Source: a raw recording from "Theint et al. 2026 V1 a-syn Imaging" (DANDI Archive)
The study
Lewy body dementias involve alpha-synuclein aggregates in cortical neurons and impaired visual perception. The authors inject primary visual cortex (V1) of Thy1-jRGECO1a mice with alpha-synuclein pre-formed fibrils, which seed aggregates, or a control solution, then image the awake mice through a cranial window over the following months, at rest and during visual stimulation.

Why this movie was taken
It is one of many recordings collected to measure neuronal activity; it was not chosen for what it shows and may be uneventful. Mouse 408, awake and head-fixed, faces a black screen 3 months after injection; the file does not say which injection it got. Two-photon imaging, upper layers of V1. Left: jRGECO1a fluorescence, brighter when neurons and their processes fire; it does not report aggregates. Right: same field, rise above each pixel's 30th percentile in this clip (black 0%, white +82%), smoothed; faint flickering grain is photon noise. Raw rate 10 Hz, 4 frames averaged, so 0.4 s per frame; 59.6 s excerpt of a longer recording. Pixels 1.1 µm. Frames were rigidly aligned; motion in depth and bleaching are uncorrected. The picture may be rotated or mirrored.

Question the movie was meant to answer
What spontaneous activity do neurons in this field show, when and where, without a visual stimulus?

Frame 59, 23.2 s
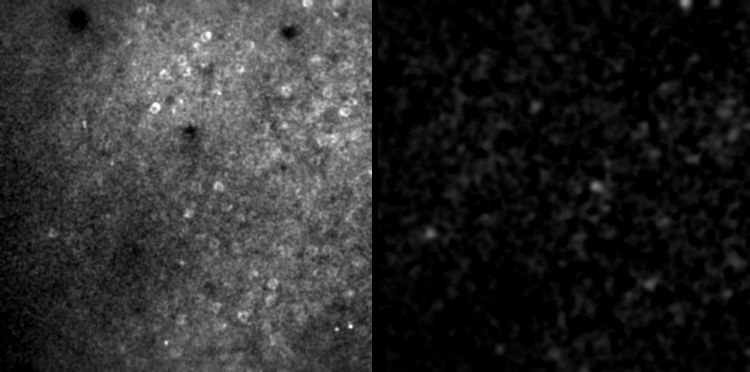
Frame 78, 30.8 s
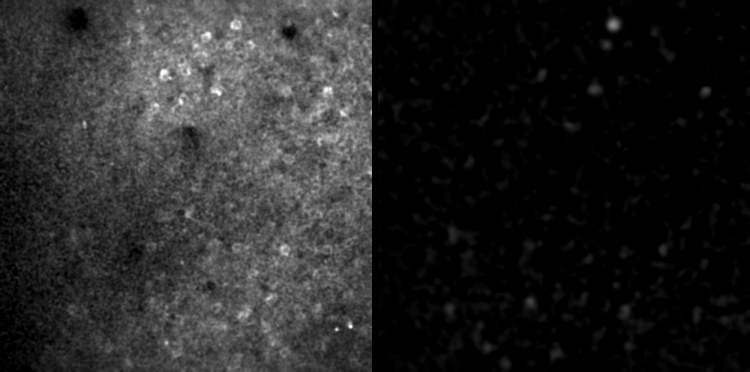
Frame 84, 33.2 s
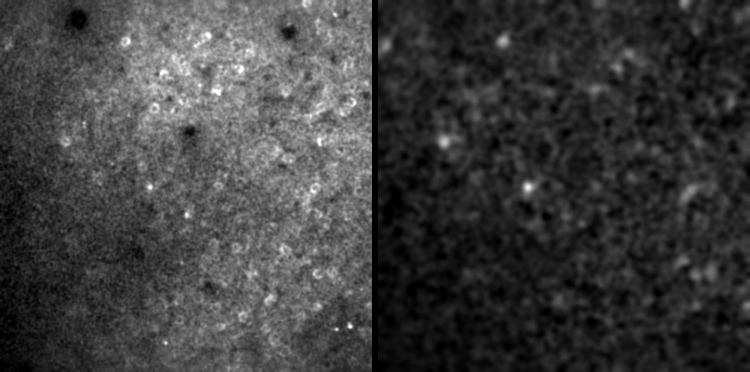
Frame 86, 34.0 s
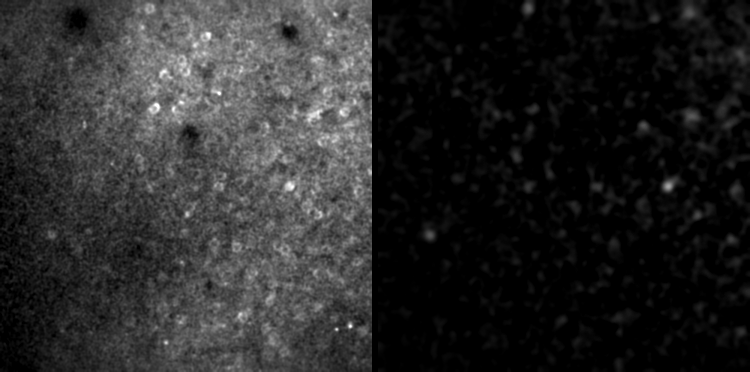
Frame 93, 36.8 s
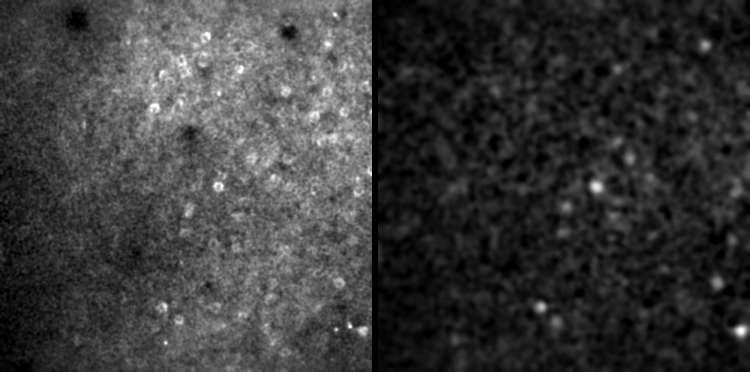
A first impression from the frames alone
A dim-side cell is raised mainly as broad events collapse, not at their peaks. Seen: what looks like the same small site is raised at 23.2 and 23.6 s (end of the 21.2 to 22.8 s event), 34.0 s (end of the 33.2 s event), 41.6 s (end of the 40.8 s event) and 44.0 s (lull). It is not evident in the sampled peak frames at 21.2, 33.2, 40.8 or 53.2 s. The notes treat dim-side firing as rare and unlinked, so this recurrence is new. Inference: the neuron could be suppressed while shared drive is high and rebound or be released afterwards, or it could belong to a minority negatively coupled to the population. Other explanations: it is simply easier to see when neuropil is low, or a small depth shift at the end of an arousal or movement bout brings it into focus. I chose it after looking, from a few weak rises.

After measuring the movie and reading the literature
Lone cell's after-burst flashes: link not established
One real cell in a dim part of a mouse's visual cortex flashed eight times in a minute; four flashes closely followed a peak of widespread activity and four did not, so a link to the end of such activity is not established.

The deciding test, the full 300 s at 10 Hz, cannot be run here, and the test on events the reader did not list came out against the claim, though with only four events.

What is seen: one soma-sized site on the dim side flashes 8 times in 59.6 s, always at the same place, by about 25-57% over its surround, rising within a frame or two and decaying over a few. It is flat at the four peak frames named, and this is not a visibility effect: the raw trace is flat too, and copies of its own transient are recovered equally well when the field is bright (0.81 against 0.82). Frame averaging or projection could not make such a local, repeated transient. Depth was not measured, but in-plane shifts are ordinary. That it is a neuron is inferred.

What is not established is the timing. Four of eight events start one or two frames after a field peak, against 33% of frames (p=0.25). Three of eight fall in a steep-collapse window, against 22-24% (p=0.27), and most of the 17 collapses carry no event. Field brightness drops by 1.47 SD at the four onsets behind the reader's list and by 0.24 SD at the other four (p=0.33). The stills had twice the share of steep collapses that the unshown frames had (18% against 9%), and three of the four unlisted onsets were never shown.

Several measurements favour the reader. Over all eight onsets the drop is 0.86 SD (p=0.014), it survives leaving out any one event (p at most 0.041), and it appears without neuropil subtraction. Seven of eight onsets lie in falling frames, and seven of eight below the mean. The site has the second lowest correlation with field change of 160. But it was picked out for this very feature, and the best of 70 sites would reach about p=0.014 by chance. The correlation shrinks to -0.05 without subtraction, and with listed events masked it turns to +0.12. In five other movies, sites that fire on field falls are rarer than chance, and extremes in one half of a clip do not hold in the other.

The simplest account is a sparse, weakly coupled V1 cell. Such soloists are described by two-photon imaging of mouse V1 (PMC6557841). Firing at population offset is what would be new, and 8 events do not show it. Suppression, rebound and any link to alpha-synuclein are untested; the injection is unknown and the source paper could not be opened. I give the novel reading 8%.

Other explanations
(1) Genuine release, rebound or negative coupling: about 15%. For: the 8-onset result above, rank 1 of 70 and 2 of 160. Against: p is uncorrected for picking the site; the unlisted 4 events do not show it; no such class in 5 other movies. Mechanism wholly untested.
(2) Neuropil over-subtraction as main cause of the negative correlation: about 12%. For: full-trace correlation with field change is -0.05 (p=0.24) unsubtracted, -0.17 at 0.7, -0.22 at 1.0. Against: onset timing is the same in the unsubtracted trace.
(3) Easier to see when neuropil is low: about 2%. Injected copies were recovered equally at high (0.81) and other (0.82) field brightness, and peak frames are flat. It can still have shaped what the reader noticed in the stills.
(4) Depth shift or motion: about 1%. In-plane shift at events 0.1-0.32 px (median 0.30 for all frames), frame similarity z -0.6 to 1.9. Depth itself not measured.
(5) Different neighbouring objects: below 1%. A separate cell about 21 px away fires at frame 106.

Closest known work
Nearest opened: PMC6557841 (passages), two-photon mouse V1: pyramidal cells form a continuum from weakly coupled soloists to choristers in spontaneous activity, and a subtype of SST interneuron is network-uncoupled. Same: area, method, a cell firing apart from the population. Differs: no firing at population offset in the passages read; that timing is all that would be new, and it is not established here. PMC13171287 (passages), macaque V1/V4: choristers couple to ON-OFF transitions more than soloists, and single cells can change coupling there. Differs: species, electrophysiology. PMC8643497 (passages), mouse S1 after striatal fibrils: more spontaneous activity, correlations unchanged at rest; nothing on offset firing in those passages. PMC8853659 (passages): human MEG and pupil, not single cells. PMC5030095: abstract only. PMC4449271 and PMC6525101 could not be opened and were not used.

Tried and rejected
Vessel brightness, frame similarity and in-plane shift: the last two show nothing event-locked; vessel brightness follows the field (r=0.71) and so cannot isolate depth; puncta saturated. Detection bias: rejected by injection. Different objects: rejected by centroids. Zero-lag level coupling: not significant, p=0.14-0.24. Fall relative to the two previous frames: -0.65 SD, p=0.027, lowest of 96 sites, in favour of the reader. Unsubtracted trace follows the field positively (0.19 at lag 0, 0.25 one frame later), against negative coupling. Weaker rises are mixed: frames 20, 92 and 124 come when the field is about 1 SD high; 94 and 99 come on a falling field. Averaging, projection and excerpt: 4-frame averaging cannot create one-site transients, but hides whether onset precedes or follows the fall; the rectified right panel darkens the field at low activity and made these frames stand out; a 60 s excerpt of 300 s gives only 8 events.

